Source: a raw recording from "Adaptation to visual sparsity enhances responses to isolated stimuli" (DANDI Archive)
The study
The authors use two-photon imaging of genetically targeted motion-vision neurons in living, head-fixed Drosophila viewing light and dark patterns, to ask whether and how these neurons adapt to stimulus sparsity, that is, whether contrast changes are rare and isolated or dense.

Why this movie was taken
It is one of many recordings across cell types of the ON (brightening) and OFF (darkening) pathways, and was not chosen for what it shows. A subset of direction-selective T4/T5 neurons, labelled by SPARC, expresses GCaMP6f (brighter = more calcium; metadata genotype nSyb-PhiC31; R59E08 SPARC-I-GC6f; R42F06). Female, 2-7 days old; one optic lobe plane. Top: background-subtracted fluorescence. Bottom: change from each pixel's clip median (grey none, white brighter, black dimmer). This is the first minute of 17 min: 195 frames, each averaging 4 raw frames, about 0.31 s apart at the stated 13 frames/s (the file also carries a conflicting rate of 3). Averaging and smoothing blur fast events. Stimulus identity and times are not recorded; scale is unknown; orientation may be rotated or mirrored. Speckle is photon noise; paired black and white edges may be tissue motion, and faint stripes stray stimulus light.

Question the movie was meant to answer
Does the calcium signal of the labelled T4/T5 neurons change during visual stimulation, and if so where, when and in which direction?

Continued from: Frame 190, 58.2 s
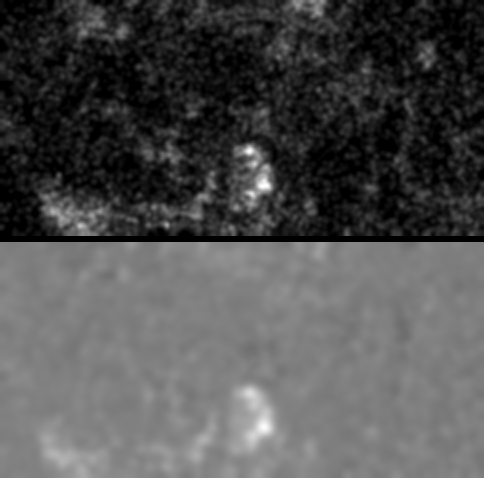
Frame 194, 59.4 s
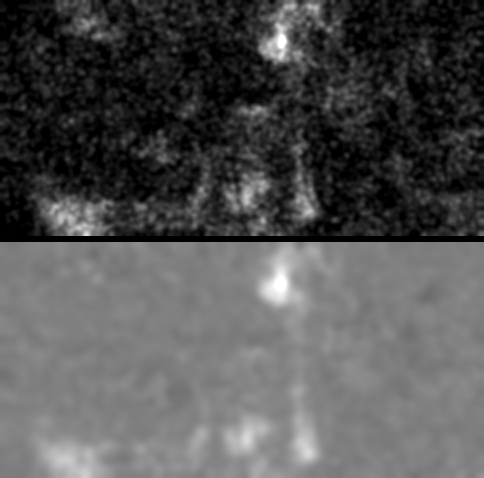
The edge cluster and thin process that followed the two-arbor group at 9 to 12 s are following it again. A spot at the tissue edge appears at 58.5 s and grows into a lobed, intensely bright arbor by 59.4 s. It occupies the place of the opposite-edge cluster that peaked near 10.5 s. Also from 58.5 s the thin process beside the curved arbor rises, its swollen end strengthening to 59.4 s, when a faint line nearly joins it to the edge arbor. Repeated joint activity and that line favour one cell with two compartments, perhaps dendrite and terminal, or neighbours sharing input. Growth over about a second suggests continuing depolarization.

In the curved arbor, signal shifts from the crescent's outer swellings to inner ones by 58.8 s, then drops by 59.4 s, so neighbouring branches or cells may be driven in turn, though a small depth shift could contribute. The corner patch strengthens until 58.8 s and then holds, outlasting the curved arbor as it did after 10 s; the thin neurite between them stays visible but weak.

Tuft site, two arbors, then edge cluster and thin process is the sequence seen from about 8 to 11 s, with similar delays, some 49 s later. A recurring visual stimulus that reaches the same receptive fields in the same order explains this best, although movement-linked input is not excluded.

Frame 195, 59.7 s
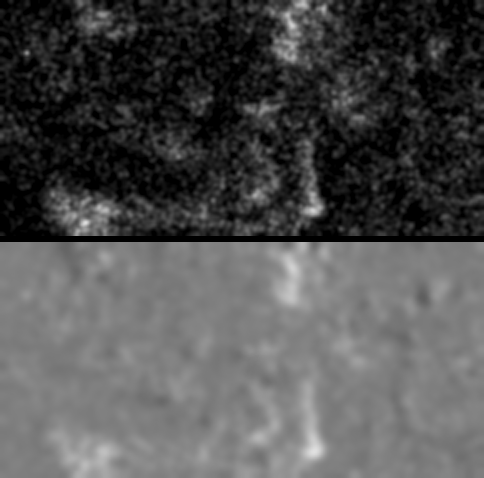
The strongly loaded edge arbor has lost part of its calcium signal within one frame, while the thin process and its swollen end stay bright. The brain has moved again: resting patches across the plane shift together and paired edges return. With that displacement allowed for, the arbor is down by about two fifths and the curved arbor by more than half, whereas the process is unchanged. Rapid clearance after channels close, with calcium leaving GCaMP6f, could produce the drop, but some of the arbor may also have left focus. Its remaining signal is a narrow, elongated branch rather than a lobed mass, which fits either explanation.

The process keeps its signal, suggesting continuing calcium entry or slower clearance there, and near 11 s too it outlasted the decline of the edge cluster from its peak. The faint line toward the arbor is no longer clear, so the one-cell reading from 59.4 s is weaker, though not excluded. The curved arbor fades to a thin crescent, and the corner patch remains modestly raised. Faint new patches elsewhere are probably displacement or refocusing, not recruitment. The clip thus ends partway through a sequence that closely resembles the one from 8 to 11 s, which points to recurrent rather than random drive; whether the stimulus itself or movement linked to it supplies that drive is unresolved.

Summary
T4 and T5 neurons compare brightening (T4) or darkening (T5) at neighbouring visual points. Motion in the preferred direction depolarizes them, calcium enters, and their axons signal to one lobula plate layer. Here a sparse labelled subset stayed mostly near rest while small arbors loaded calcium in turn. After a quiet start with scattered weak rises, a spot and a forked tuft were active at 7.7–8.3 s and again, in the same order, at 11.4–12 s. Two arbors and the neurite between them stayed active together from about 8 to 10.5 s, followed by an edge cluster and a thin process. An elongated arbor flared at 14.5 s. A bar-shaped neurite was raised from about 12.6 to 23 s and again from about 37 to 44 s. From 23.1 to 26.5 s activity crossed the plane in one direction; it fell together by 27.1 s and the plane rested until 32 s. From 32.3 to 36 s, and from 44.9 to 48.3 s, it crossed in the opposite direction. After a second rest the tuft site, the two arbors, then the edge cluster and thin process returned from 57.5 s, as the brain moved. Many rises faded within about a second, as expected when channels close and calcium is cleared; others lasted longer, implying sustained or repeated drive.

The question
Yes, calcium changes: it rises in small, separate neurites at different times, then returns toward baseline. The frames at 7.7, 8.9, 11.4, 14.5, 24.0, 32.6, 34.8, 38.5 and 46.5 s show increases without the matching dark edges that movement would give. I saw no convincing fall below baseline; dark areas mostly had bright partners, fitting displacement, though the dim resting signal could hide small decreases. Visual drive is probable but not proven, because stimulus times are missing. Two other flies with the same labelling, also recorded from the start, are active near 24–26, 33–36 and 46–48 s and quiet near 28–32 s, as here. Their active area follows this fly's with correlations of 0.46 and 0.44 (about 4% of random time shifts match this) and each other's with 0.67, which a shared stimulus programme would explain. A Mi1 recording begun at another point of its session does not match (0.05). The movie cannot separate T4 from T5, or reveal preferred direction or adaptation to sparsity. Signals at 57.5 and 59.7 s are mixed with movement, but gains remain after allowing for the displacement.

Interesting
1. Whole groups recur. The two arbors and their link are active near 9, 34.5 and 58.5 s (spatial correlation with 8.9 s of 0.79 at 34.5 s and 0.86 at 58.2 s, against 0.1–0.2 in unrelated frames), and the edge cluster and thin process follow at 9–12 s and 58.5–59.7 s. The plane as a whole resembles itself most after about 49 s (0.40), with a weaker match near 25 s (0.17). A repeating stimulus fits best; I am confident of the recurrence, moderately of the cause. Small brain movements accompany each onset of this group, but one near 49 s came without it. Stimulus logs and tracking of the fly would decide.

2. The order of recruitment reverses. Onset follows position along the plane one way at 23–26.5 s (rank correlation 0.69) and the other way at 32–36 s (−0.58) and 45–48.5 s (−0.88). The two other flies show the same signs, although not every sweep is significant. Motion crossing a retinotopic map in opposite directions would do this; my confidence is moderate. Receptive-field mapping would test it.

3. Response length varies: the spot at 7.7 s lasts under a second, the two arbors stay loaded for over two seconds, and the bar-shaped neurite stays raised for many seconds in two separate periods. Different stimulus preference, input duration or calcium clearance could explain this. I am confident of the difference, not its cause. Identical flashes with voltage and calcium imaging would separate them.

